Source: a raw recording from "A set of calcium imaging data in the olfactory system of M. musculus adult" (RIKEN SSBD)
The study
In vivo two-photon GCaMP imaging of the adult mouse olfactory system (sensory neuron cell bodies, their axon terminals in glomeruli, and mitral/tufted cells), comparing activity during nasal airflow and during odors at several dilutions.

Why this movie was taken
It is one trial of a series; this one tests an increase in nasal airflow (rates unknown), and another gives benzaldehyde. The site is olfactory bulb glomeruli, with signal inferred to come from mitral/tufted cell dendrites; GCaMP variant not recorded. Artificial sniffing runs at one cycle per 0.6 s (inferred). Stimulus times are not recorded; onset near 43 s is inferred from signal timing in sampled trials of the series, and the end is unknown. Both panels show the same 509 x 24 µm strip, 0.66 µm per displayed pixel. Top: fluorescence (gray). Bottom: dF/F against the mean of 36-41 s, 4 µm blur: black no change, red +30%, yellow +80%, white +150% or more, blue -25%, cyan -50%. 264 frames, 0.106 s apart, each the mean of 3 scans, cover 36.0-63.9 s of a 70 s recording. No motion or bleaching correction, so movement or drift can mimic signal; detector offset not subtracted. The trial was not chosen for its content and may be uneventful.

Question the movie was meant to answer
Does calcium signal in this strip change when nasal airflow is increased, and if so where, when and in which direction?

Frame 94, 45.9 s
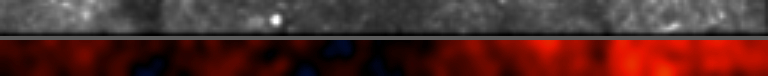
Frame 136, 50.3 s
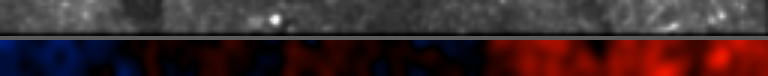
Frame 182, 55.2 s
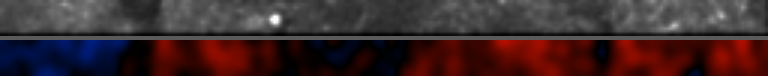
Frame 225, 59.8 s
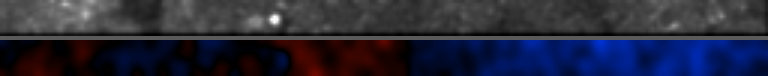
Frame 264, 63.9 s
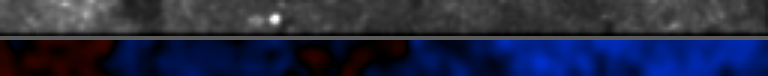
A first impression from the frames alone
Calcium undershoots for at least eight seconds in the zones that responded most. After about 56 s the two far zones fall to about -15% and then stay about 8-10% low to the end, easing only slightly. The middle zone and the tissue beyond the spot return to near baseline or above. Such a duration is long for GCaMP decay or one sniff of inhibition. Adapted sensory input, slow post-stimulus inhibition, or an activity-dependent outward current in the tufts could explain it. A further possibility is hemodynamic: activated glomeruli recruit blood flow, and dilating overlying vessels could dim fluorescence for seconds. The same zones were already a few percent below their mean at 42-43.5 s, so a slow local decline may account for part of the deficit.

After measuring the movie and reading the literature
Smell-relay zones go quiet after stronger airflow
In one recording, the two smell-relay zones that responded most to stronger nasal airflow stayed about 11-15% dimmer than before for at least 7 seconds afterwards, with smaller ripples at each sniff, and a different zone did the same after an odor; the cause was not tested.

Missing first: no reference dye, recorded flow, sensory-axon movie, sham or repeat airflow trial. What follows is one airflow and one odor trial from one strip; cause is inferred.

The strip crosses several zones, probably glomeruli, whose calcium ripples with each 0.6 s artificial sniff. When airflow rises, the two far zones brighten by about 70%, run down to about 20%, and drop near 55.3 s. They then settle 11-15% below their starting level until the file ends. In these two of six zones, all 11 sniff means after 57 s lie below the lowest pre-onset sniff mean; in the odor trial the same holds for one zone, B. The first reader was right about place, direction and duration.

The pre-onset slide could by itself cover the deficit in far2 and the seam, but both rise after 57 s, far1's slope predicts only -6%, and slope does not predict outcome across 12 zone-trials.

In all three clear cases the sniff ripple shrank too: to 0.62, 0.77 and 0.38 of baseline. The affected zones switch with the stimulus, and far1 was more active during odor than airflow yet kept its baseline afterwards. The deficit follows early peak and run-down better than total activity; run-down is ahead of peak in eight zone-trials but not clearly in twelve, and it was chosen after looking.

The likeliest reading is that adapted input or slow inhibition outlasts the stimulus and subtracts from ongoing sniff-driven activity. Blood-flow dimming is weakened, not excluded: uniform dimming would need a detector offset above the 0.078 ceiling, clearly so only for odor B. A lower flow after the step, and in the airflow trial inhibition from the mid zone, remain open. The mid zone's rise is not explained by simple adaptation, and the pixel-map test failed in far2.

Could processing have made it? Three-scan averaging and light smoothing cannot create a seven-second step confined to some zones. Choice of baseline and the unsubtracted offset change its size, not its sign. The strip is a 24 um excerpt, so slow axial movement is unmeasured, but neighbouring zones move in opposite directions.

Post-odor suppression of responding mitral/tufted glomeruli lasting seconds is in print (PMC13066794). The airflow version and the smaller sniff ripple were not found in what I read; the probable source paper and Wu 2017 could not be opened. I score it as a new case of a known kind.

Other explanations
1. Hemodynamic dimming, about 15%. Tested on sniff modulation: one uniform dimming would explain both mean and modulation if detector offset were 0.108 (far1, CI 0.074-0.122), 0.109 (far2, CI from below 0 to 0.164) or 0.125 (odor B, CI 0.110-0.134). The dimmest time-averaged pixel, 0.078, caps the offset. So it is contradicted in 1 of 3 cases (odor B), nearly so in far1 and not in far2. It would need 38%, 21% and 60% dimming. Fine texture fell to 0.76, 0.83 and 0.50, which dimming also predicts, although the texture itself grows with activity. Against: far1 was more active in the odor trial without dimming. Vessels not measured.
2. Flow falling below its starting rate after the step, about 10%. A and B are not persistently low and mid rises, but zones may differ in sensitivity and flow was not recorded.
3. Activity-dependent outward current in the tufts, about 10% as sole cause. It should follow total activity, which far1 contradicts; it could follow the early peak.
4. Lateral inhibition from mid: open. After odor, B is at its minimum by 57.1 s while mid is still below zero until about 58.8 s, so mid cannot start it. After airflow, mid rises from about 56.4 s while the far zones are still falling, so timing does not exclude it.
5. Slow decline or bleaching, under 5%: drop follows offset, neighbours spared.
6. Motion or focus, under 5%: small shifts, opposite signs in neighbours; slight axial movement cannot be measured.
7. Slow GCaMP decay cannot give values below baseline.
Probabilities are rough and causes can combine.

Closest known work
Nearest, PMC13066794 (passages read): two-photon GCaMP6f in mouse mitral/tufted dendrites; glomeruli that responded to an odor are suppressed for seconds afterwards while others become active. Same: cell type, inverted after-effect, duration. Our odor-trial result is this known effect. Left as new, if anything: the same after an airflow step, and the accompanying loss of sniff modulation, neither found in the passages read.

PMC8059884 (passages read): suppressive mitral/tufted calcium responses often come with reduced glutamate input. Differs: odors, mainly during stimulation.

PMC4585128 (passages read): 30 s of odor lowers later glomerular responses for minutes, attributed to sensory neurons. Differs: test responses, not baseline.

PMC13116878 (passages read): basal glomerular activity depends partly on nasal airflow. Differs: no after-effect of a flow step found in the passages read.

PMC3027679 (passages read): rat mitral/tufted activity depends on deodorised flow rate. Differs: no post-step undershoot in the passages read.

PMC12506969 (passages read): airflow discrimination, inhibitory-network calcium. Differs: no such undershoot in the passages read.

PMC6596515 (Wu 2017, airflow patterns in the bulb): not opened, not in the open collection; it could already contain this.

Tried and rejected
Pre-onset slope as the cause: r = 0.23 with outcome. Motion: small shifts. Using the mismatch between modulation and mean as proof against dimming: withdrawn after the offset test, since it holds only in odor B. Plateau or whole-response mean as predictor: weaker in every summary. Pixel maps: agree in far1 and odor B, not far2. Gap width as a vessel measure: no change in the airflow trial, but in the odor trial the dark gap goes from 37 to 45 px during the response and 40 px after, confounded by brightening neighbours. Sniff phase: no change beyond about 0.1 cycle in the airflow trial.

